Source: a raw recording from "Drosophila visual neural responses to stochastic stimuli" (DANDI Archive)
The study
The authors altered ion channel expression in single cell types of the fly motion-detection circuit to ask how the timing of excitatory and inhibitory inputs sets speed tuning. T4 (light edges) and T5 (dark edges) are direction-selective cells; T4 receives excitation from Mi1 and Tm3 and inhibition from Mi4 and CT1.

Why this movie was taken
It is one of many recordings of T4 and T5 activity during visual stimulation, made to compare manipulated flies with controls. Going by its label (T4T5_GC6f_Mi1), this living female is a genetic control: Mi1 driver, no manipulation. Two-photon imaging (930 nm) of the optic lobe; T4 and T5 express GCaMP6f, brighter when calcium rises. Left: fluorescence, fixed contrast. Right: dF/F against each pixel's 25th percentile in the clip, from -46.1% (black) to +607.0% (white), dim pixels damped. The clip is the first 780 of 12762 raw frames, 4 averaged per frame: 195 frames, 0 to 59.69 s, assuming 13 Hz (the series header says 3 Hz, taken as an error). Averaging blurs fast events. Frames appear already motion-corrected, so black margins or jumps may occur; bleaching is uncorrected. Smoothed 1 px, enlarged 2x; scale unrecorded; orientation uncertain. Stimulus content and times for this clip are not stored. Horizontal stripes or uniform flicker are probably stray stimulus light.

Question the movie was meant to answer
Does calcium in T4 and T5 cells of a control fly change during the session, and if so, where and when?

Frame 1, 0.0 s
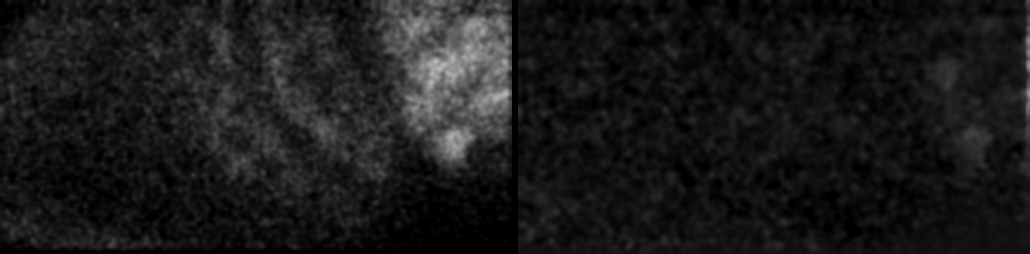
T4 and T5 neurons, the first strongly direction-selective cells on the fly's motion pathway, are close to their resting calcium level as the clip opens. T4 dendrites sit in medulla layer 10 and respond to moving light edges. T5 dendrites sit in lobula layer 1 and respond to dark ones. Both send axons to the lobula plate, where four subtypes sort into four layers: front-to-back, back-to-front, upward and downward [PMC5997761]. From other work, a T4 cell compares inputs offset in space and time: excitation from Mi1 and Tm3, with inhibition from Mi4 and CT1, so one direction of motion depolarizes it, opens calcium channels and brightens GCaMP6f. Here the Mi1 driver is present without a channel manipulation, so this fly should show the normal tuning against which altered flies are judged.

The faint curved bands, in two pairs on either side of a dim gap, are probably the four lobula plate layers. The bright mottled region beside them is probably the cell-body rind, since T4 and T5 cell bodies lie in the lobula plate cortex and their fibres pierce the layers [PMC6797552]. If so, the band farthest from it is layer 1 and the band next to it layer 4. Nearly all the tissue is at rest, but the rounded tip of the bright region already stands about 0.7-fold above its quiet level.

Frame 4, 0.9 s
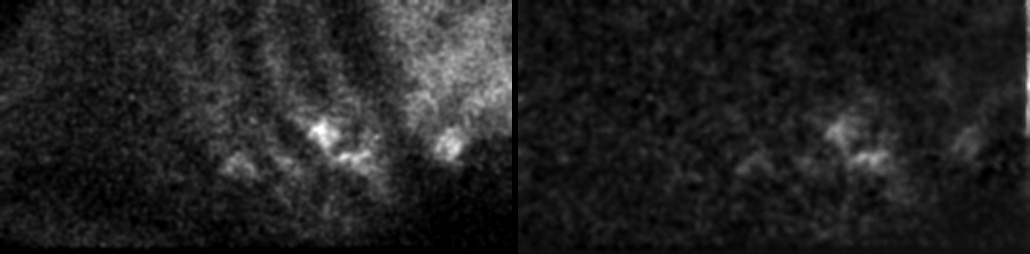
T4/T5 terminals in a small part of the bands take up calcium, the first clear response of the clip. A faint rise by 0.3 s becomes, by 0.6 s, a strong signal toward the tapered end of the pair of bands next to the bright region, mainly the third band. By 0.9 s two patches there are about equally active, and a weaker patch has appeared across the dim gap, in the outermost band. The rest of the bands stays near baseline, so a few retinotopic columns are responding, probably to local motion, in layers with different preferred directions. The staggered onset would fit an edge crossing neighbouring columns, but stimulus timing is unknown. GCaMP6f lags voltage, so the cells depolarized somewhat earlier.

The bright region barely changes apart from its tip, whose calcium signal climbs further. A rounded cell-body-like spot gaining signal alongside the layers would fit a neuron whose terminal is active, though the two cannot be linked here.

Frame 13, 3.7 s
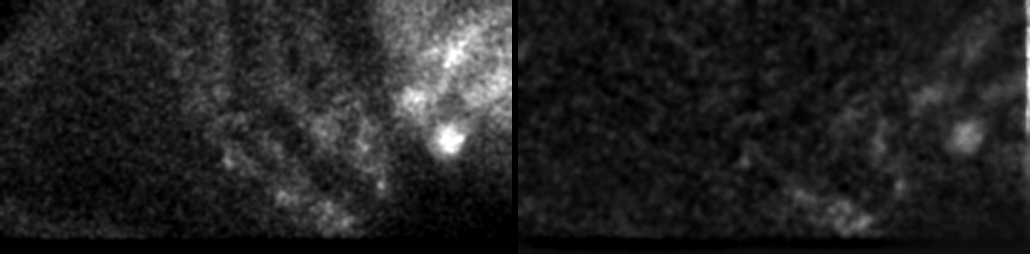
The response spreads through the tapered half of the bands and then weakens, without becoming a clean travelling wave. The first patches stay active while the outermost band's patch strengthens from about 1.2 s and the tapered ends of the bands join, strongest near 2.2 s. So columns reached later add to those already active, rather than replacing them. That spread toward the tapered end could be a slow edge crossing retinotopic columns, but unequal response delays or sustained local input fit as well. By 3.7 s the early patches have lost more than half their signal, leaving a weaker strip at the far end. The decline probably reflects falling input and calcium clearance.

The bright region follows a slower course. Its rounded tip climbs until about 3 s, to roughly three times its quiet fluorescence, and holds there, while a second spot and oblique streaks emerge from 1.8 s. Slow calcium build-up in cell bodies and their neurites would fit. The tip does not move sideways as it brightens, although movement in depth remains possible.

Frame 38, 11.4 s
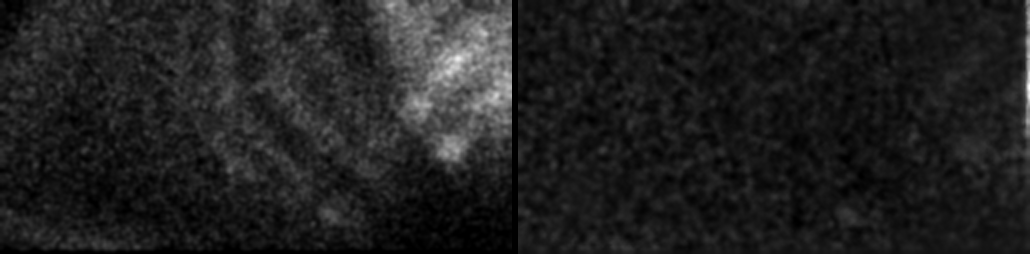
T4/T5 terminals respond again, and different bands are active at different times, before calcium returns almost to baseline by 11.4 s. In the pair of bands next to the bright region, patches are clear by 4.9 s and persist through 8.9 s. Across the gap, the outermost band's patch is weak until about 8 s, strengthens abruptly by 8.3 s, and outlasts the others at 10.2 s. The tapered ends, which had faded by 6.2 s, also light up again at 8.9 s. This partly independent activity would fit lobula plate layers holding terminals with different preferred directions, driven by changing motion. The same sites flare and fade in place, so no edge visibly crosses the columns, and the stimulus is unknown.

The rounded tip of the bright region stays high throughout these episodes, then declines after 8.9 s. By 11.4 s it has lost about two thirds of its excess but is still raised. Because it dims strongly with little sideways shift, a real, slow calcium signal is more likely than displacement, although movement in depth remains possible. Its sustained time course suggests slow clearance or repeated input.

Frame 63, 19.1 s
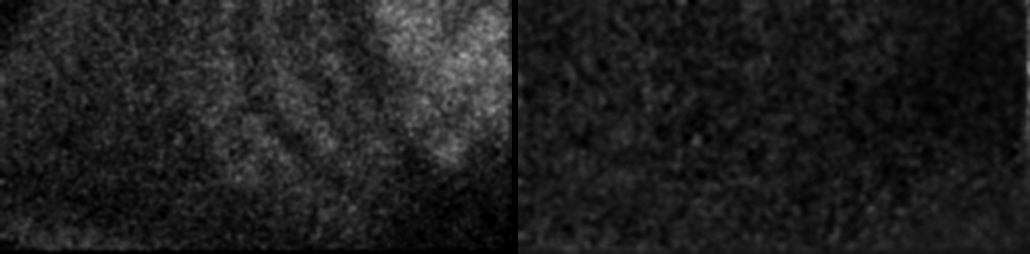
A wave of calcium travels along the outermost band of T4/T5 terminals, away from the tapered ends. It starts there at 11.7 s, fills a stretch partway along at 12.0–12.3 s, breaks into hot spots farther on by 12.6 s, and reaches the field edge at 13.5 s. Each place is active for only about 0.3–0.9 s, as expected if an edge crosses successive retinotopic columns. The other bands stay near rest, except that the second band lights briefly at the field edge at 13.5–14.2 s, just behind the wave. One direction preference is therefore mainly driven. If the outermost band is lobula plate layer 1, that would be front-to-back motion, but this rests on a guessed orientation.

A thin, straight process outside the outermost band also brightens at 13.5–13.8 s. It is probably a T4/T5 axon bundle carrying signals into the layers from the dendrites.

From 15.4 to 19.1 s the bands stay at baseline, and the bright region's tip and streaks lose their remaining excess. The wave brings no new rise there, so activity in this one layer is not enough to raise the region's calcium visibly.

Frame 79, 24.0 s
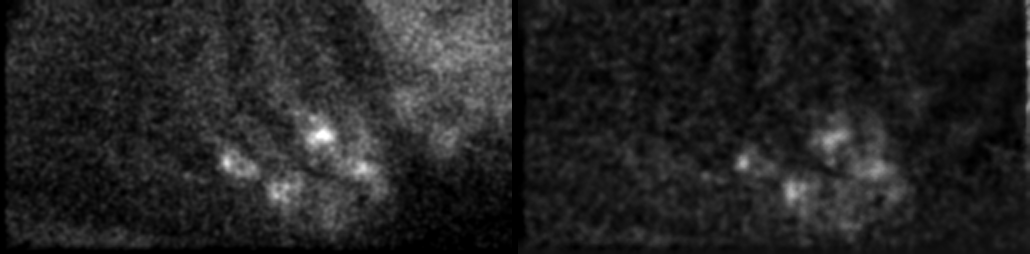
T4/T5 terminals start a new wave after more than nine seconds at rest. The bands stay at baseline through 23.4 s, so the cells show little spontaneous calcium activity here. At 23.7 s the tapered ends of the bands light up first. By 24.0 s four compact patches are bright farther along, two in the outermost band and two in the third band, one pair on each side of the dim gap, while the ends weaken. This order shows activity already moving away from the tapered ends, as an edge crossing successive retinotopic columns would produce. A whole-field flash would not. The second band, between the two active ones, stays much dimmer, so the wave selects layers rather than spreading through the neuropil. If the bands are lobula plate layers, one horizontal and one vertical preference are driven together, as oblique motion could do.

The image is offset in this frame, so the fly's tissue may have moved, but a shift alone cannot explain such strong new patches among faint bands. The bright region's tip remains near baseline, consistent with the slower calcium course proposed for it earlier.

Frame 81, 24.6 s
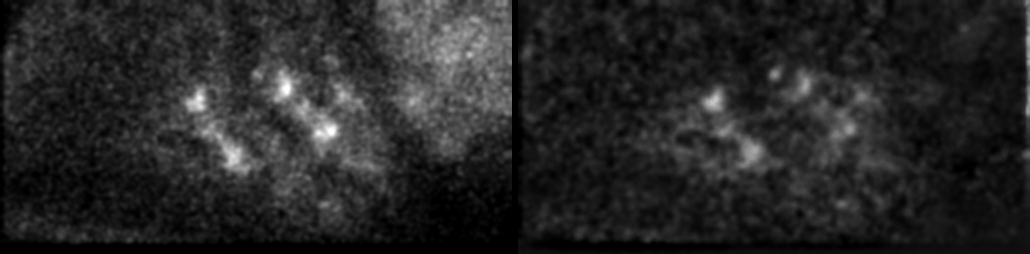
T4/T5 activity sweeps along at least two bands in parallel, away from the tapered ends. In the outermost band, the patch nearer the tapered end fades by 24.3 s as its neighbour peaks; by 24.6 s that neighbour has dimmed and a new patch is active farther along. The third band, on the other side of the gap, shows a similar advance, while the tapered ends weaken. The bright region hardly shifts, so tissue displacement cannot explain this.

A moving edge is probably crossing successive retinotopic columns. The direction and speed nearly match the wave that ran up the outermost band at 11.7–13.5 s, so the same layer has now responded twice to the same direction. That is what a lobula plate layer with one preferred direction should do. The new feature is the parallel wave in the third band. Each layer maps the same visual space, so one edge can drive two layers in step when its direction lies between their preferences. Oblique motion would therefore explain the pairing, though the stimulus is unknown.

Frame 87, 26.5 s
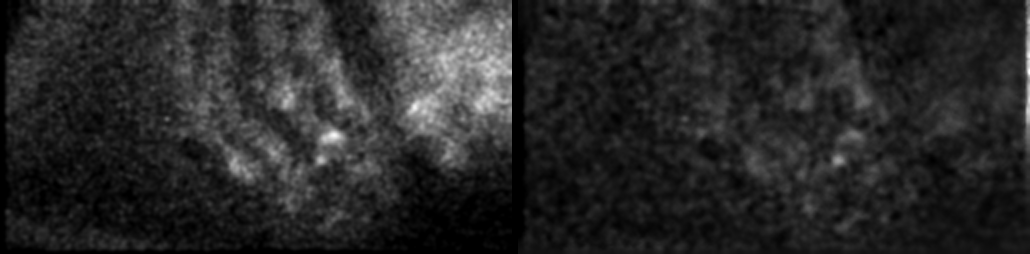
T4/T5 terminals in the two bands that carried the wave lose about half their calcium by 26.5 s, while the other two bands slowly gain some. In the outermost band the front reaches the field edge by about 25.5 s, leaving the imaged columns. Behind it the sites fade in place, and the third band's strongest spot peaks only at about 24.9 s and still leaves hot spots at 26.5 s. Meanwhile the innermost band, next to the bright region, and more weakly the second band rise from 24.6 s to about 26 s without a sharp front.

So layers that the wave did not favour respond later and more weakly. That would fit residual or mixed motion after the edge, rather than strict one-direction activity. A tail of this length is long for GCaMP6f, so these terminals probably still receive weak input, or clear calcium slowly.

The bright region now shows a clear delayed rise. From 24.6 s, fixed patches beside its tip climb to nearly 0.8-fold above rest by 26.5 s, while the tip itself rises little. Calcium reaching cell bodies after their terminals would fit, though a change in depth could contribute.

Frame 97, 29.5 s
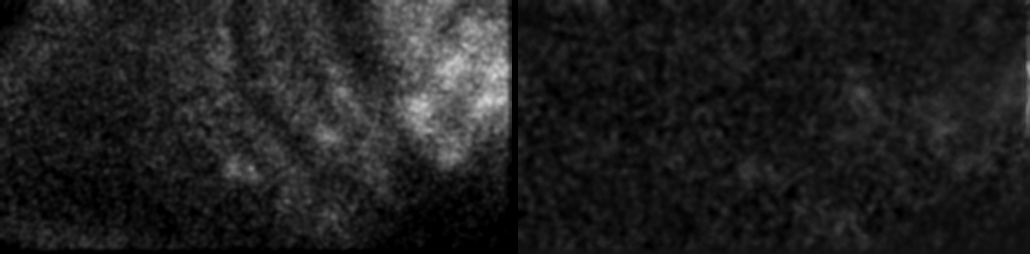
T4/T5 terminals finish clearing calcium and return almost to rest, with no new wave in the bands. The third band's spot beside the gap and the outermost patches fade steadily and are near baseline by 29.5 s. The innermost band, which had risen last, also falls last and is still faintly raised at 29.5 s. This uneven decay probably reflects how late each layer was driven and when its input stopped, rather than one shared clearance rate. A few spots remain visible in raw fluorescence with little dF/F, as expected where indicator or membrane is dense.

The bright region runs later still. Its patches beside the tip peak near 28 s, about doubling their resting fluorescence, then fall by nearly half by 29.5 s. These patches rise higher than in the first episode, whereas the rounded tip stays far below its earlier plateau, so different cell bodies seem to be engaged. The peak comes roughly 3.5 s after the wave in the bands, and the patches keep their places as they brighten and dim. That favours a real, slow signal, although movement in depth is not excluded.

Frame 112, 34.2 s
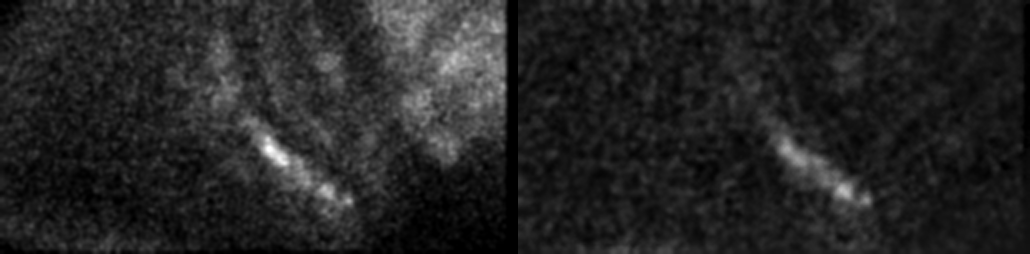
A wave of calcium travels along essentially one band of T4/T5 terminals, toward the tapered ends. After baseline activity through about 32.0 s, calcium appears in the second band, the one facing the gap, at the field edge at 32.3–32.6 s. By 33.2 s a strong patch occupies its upper stretch, and by 34.2 s that patch has nearly cleared while a continuous strip farther down is active. The front crosses most of the visible band in about 1.6 s, as expected if an edge crosses successive retinotopic columns. The other bands stay near rest, apart from a weak patch near the field edge in the innermost band, so one direction preference is mainly being driven.

This supports layer-specific tuning. The waves that ran the other way at 11.7 and 23.7 s were in the outermost band, immediately beside this one, which is silent now. Two adjacent layers thus respond to opposite directions, as lobula plate layers 1 and 2 do for front-to-back and back-to-front motion [PMC5997761]. Which of those directions this is remains a guess. The bright region shows no matching rise so far.

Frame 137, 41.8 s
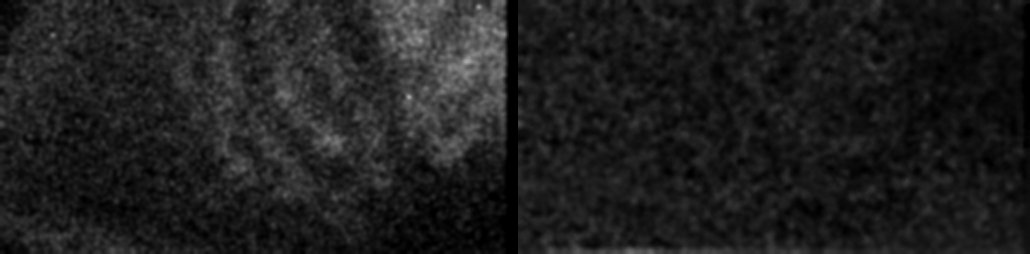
The T4/T5 terminals finish the single-band wave and clear its calcium within about 1.2 s, then stay at rest for more than six seconds. At 34.5 s the front reaches the tapered end of the second band while the stretch behind it has already halved. By 35.4 s that band is indistinguishable from baseline, and no band shows a response through 41.8 s. The edge had probably passed beyond the imaged columns, so excitation stopped. The absence of further activity again points to little spontaneous calcium signalling without effective motion.

This quick decay suggests that the longer tails after 24.6 s reflected continuing weak input more than slow clearance, although those were other layers. The faint bands still visible in raw fluorescence are resting indicator, since their dF/F is flat.

The bright region shows no delayed rise after this wave, just as it showed none after the outermost band's wave at 11.7–13.5 s. It rose only when bands next to it were active too. The cell bodies of the outer layers may lie outside this plane, or activity in one layer may be too little to raise their calcium.

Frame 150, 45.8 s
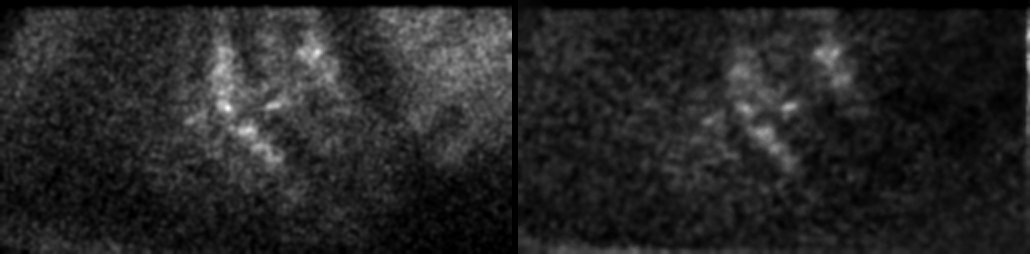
T4/T5 terminals respond again after about nine quiet seconds, with calcium entering the second band at the field edge and spreading toward the tapered ends. The bands stay near baseline until about 44.6 s. By 45.2 s the upper stretch of the second band is active alone, and 0.6 s later discrete hot spots extend well down it while that first stretch remains raised. This repeats both the layer and the direction seen from 32.3 s, as if a similar edge crossed the same retinotopic columns, perhaps faster.

Unlike that single-band wave, this one recruits a strong patch in the innermost band by 45.8 s. A short, thin process crossing the gap between the two also brightens. It is probably a T4/T5 neurite, since their fibres run across the layers. A second direction preference may be driven by oblique or mixed motion.

The tissue shifts at 45.8 s, possibly also in depth, so the finest spots are uncertain, but the second-band response began before this. The bright region shows no calcium rise.

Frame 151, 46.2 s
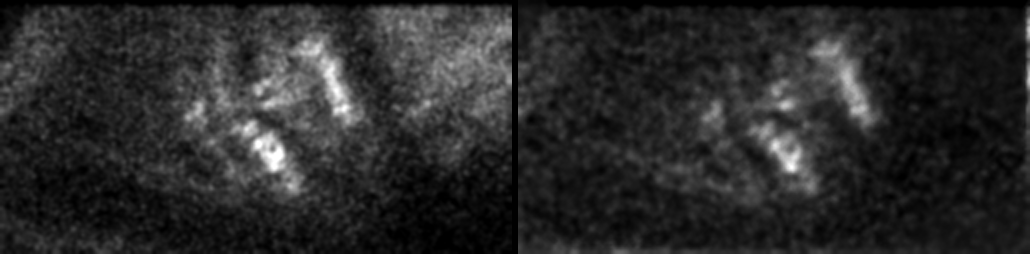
T4/T5 terminals now carry the calcium wave toward the tapered ends along two bands in parallel. Within about 0.3 s, the second band's upper stretch fades while its lower part brightens strongly, and the innermost band turns from a patch at the field edge into a long continuous strip. The activity moves along each band while the bright region stays put, so tissue movement cannot explain it. An edge crossing successive columns probably drives both bands. The short process between them stays active and gains a neighbouring spot. A small dark hole in the second-band patch may be an unlabelled neurite or trachea among active processes.

This is the mirror image of the parallel sweep at 24.6 s, in the other two bands: then the outermost and third bands carried the wave away from the tapered ends, now the second and innermost carry it toward them. Each pair of bands thus holds one layer for each sense of motion. That fits lobula plate layers, where neighbours prefer opposite directions (layers 1 and 2 horizontal, 3 and 4 vertical), and an oblique edge that reverses would drive the two sets in turn.

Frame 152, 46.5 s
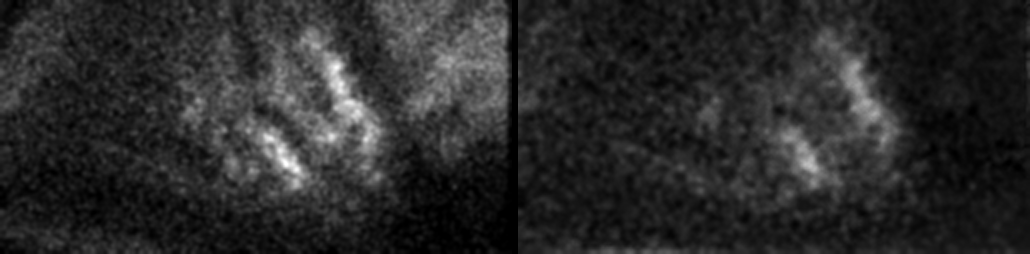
T4/T5 terminals pass the calcium wave further toward the tapered ends in both bands. In the innermost band, activity that stopped partway down at 46.2 s now continues around a bend as a weaker, patchy front, while the stretch at the field edge fades. In the second band, the broad patch narrows to a strip on the gap-facing side and reaches toward the tapered end, with its upper part dimming. Successive columns are probably gaining input as those behind lose it, as expected for one edge driving both bands.

The short process between the bands has almost lost its signal. The third band now begins to respond along much of its length, with a spot nearer the tapered end where it was active earlier, so a layer of the other set is being drawn in more weakly. Losing the process's signal within 0.3 s is fast for GCaMP6f, so a slight change in imaging depth may contribute. The bright region still shows no clear calcium rise.

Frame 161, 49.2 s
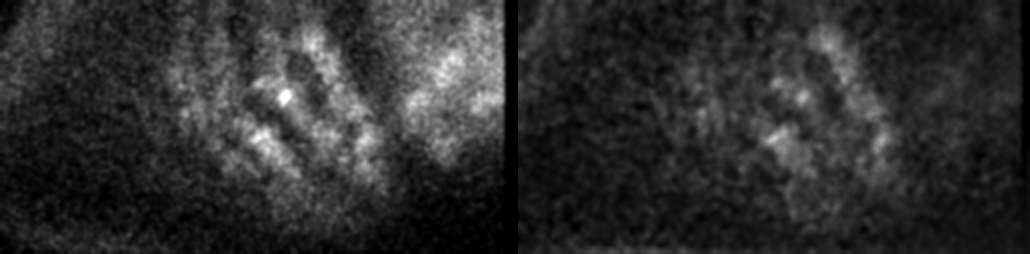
T4/T5 terminals finish the travelling wave but do not return to rest: all four bands settle into strong, sustained activity. The second and innermost bands fall to a little over half their wave peak by 47.7 s, then climb again at 48.3 s and hold through 49.2 s at about three quarters of it. Over the same time the third band rises well above its level during the wave, with a compact hot spot partway along, and the outermost band reaches a moderate plateau. Sites brighten together and show no travelling front. Layers with opposite preferences are co-active, so mixed or flickering input to many columns is more likely than another single edge, although sustained depolarization after the wave could contribute.

The bright region rises late again. Its patches and oblique streaks climb from about 46.8 s to some 0.4–0.7-fold above rest by 49.2 s, after the bands. That delay after a strong multi-layer response fits the slow cell-body idea. Many structures sharpen together, however, so tissue moving in depth could explain part of the change.

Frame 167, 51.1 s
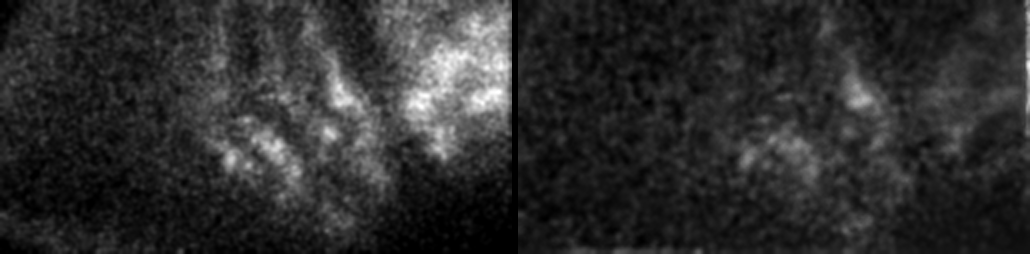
T4/T5 terminals keep a strong calcium elevation that narrows to fewer sites, with no new wave. In the innermost band, activity runs as a strip from the field edge at 49.5 s. Its outer end weakens from about 50.5 s, leaving a compact hot spot midway along at 51.1 s that is as bright as before. The second band's patch also stays active, joined by a cluster in the outermost band. The third band, by contrast, loses about half its signal, including its compact spot. The plateau has now lasted about three seconds, much longer than the 1.2 s decay after the single-band wave, so these columns probably still receive input. A very slow edge or local flicker could do this.

The bright region climbs steadily, and by 50.8–51.1 s its fixed patches beside the tip are more than twice as bright as at rest. A rise that continues while the bands only hold or decline favours a delayed, slowly accumulating cell-body signal. However, the tissue shifts at 51.1 s, so a depth change may contribute to that rise and to the sharper innermost spot.

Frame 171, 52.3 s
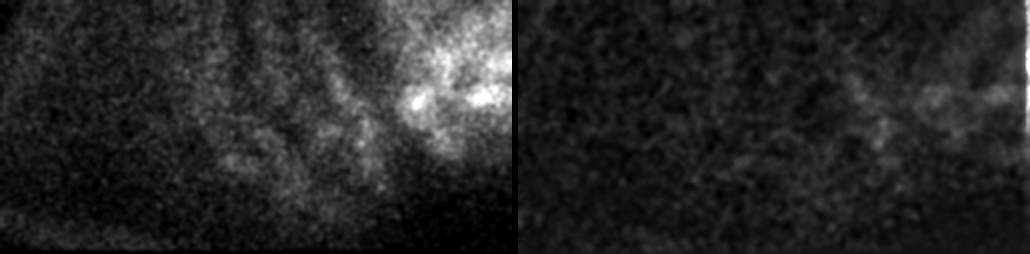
T4/T5 terminals lose the elevation they had held since about 48 s, probably because the remaining input to these columns has stopped. The second band's cluster shrinks steadily from 51.4 s and keeps only a trace by 52.3 s; the outermost and third bands fade over the same time. The innermost band's hot spot dims more gradually and still holds about two thirds of its signal. The fall in the other bands takes about 1.2 s, similar to the decay after the single-band wave, so the earlier plateau reflected continuing drive rather than slow clearance.

The bright region instead peaks as the bands collapse. Its two patches reach roughly 1.2- and 1.6-fold above rest at 52.0 s, the highest these patches have been, and have barely declined by 52.3 s. Signal that peaks while the terminals are falling supports slower calcium in cell bodies. However, those patches also sharpen in raw fluorescence while the bands blur, so a change in imaging depth could contribute to both.

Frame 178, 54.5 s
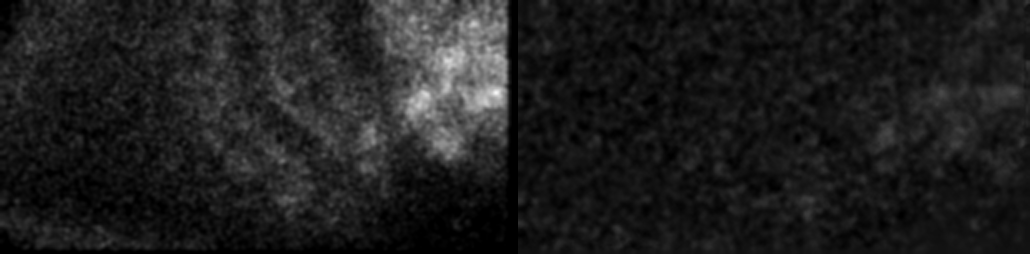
T4/T5 terminals in the bands settle close to rest, and the bright region now gives up about half of its calcium signal as well. The innermost band's site dims through 53.5 s and leaves only a faint spot beside the bright region at 54.5 s. A trace near the tapered ends lingers from 52.6 to 54.2 s without spreading. Neither forms a travelling front, so these columns have probably lost effective motion input, apart from a little residual drive or incomplete clearance.

In the bright region, the two patches stay in nearly the same place while their fluorescence falls, mostly between 52.3 and 53.8 s, and they are still about 0.6–0.8-fold above rest at 54.5 s. They rose after the bands and fall after them, which favours a real, slower calcium signal, perhaps in cell bodies or their neurites, over sideways displacement. Their edges also soften as they dim, however, so a depth change could still account for part of the loss.

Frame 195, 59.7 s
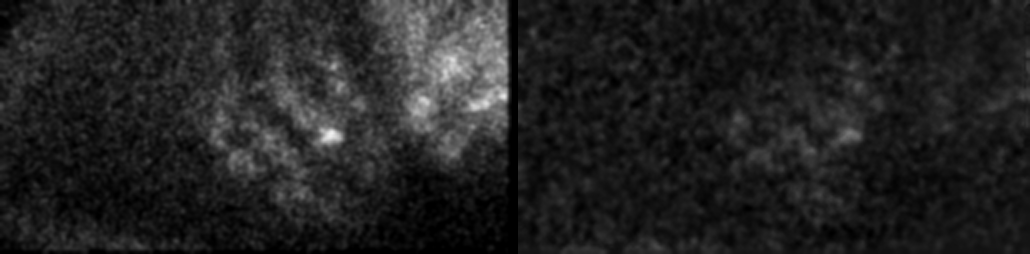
T4/T5 terminals rest for about three seconds, then regain a weak, scattered calcium signal that is still present as the clip ends. The bands are flat or nearly so from 55.4 to 57.2 s. At 57.8 s a short strip of the second band, facing the gap, rises, and by 58.8 s small patches are active in all four bands, mostly in their tapered half. By 59.7 s that strip has weakened a little, while a compact spot in the third band has become the strongest signal, locally more than doubled. No front travels along a band and layers with opposite preferences are active together, so weak or spatially mixed input, as proposed for 48–51 s, is more likely than one strong edge.

The bright region loses most of its excess by 56.3 s, completing its slower decay, though its patches stay about 0.4-fold above their quiet level. They edge up again after 58.5 s, by an amount close to the noise. That would fit the delayed response seen after other multi-band activity, but the clip ends too early to tell, and its identity as cell bodies remains unproven.

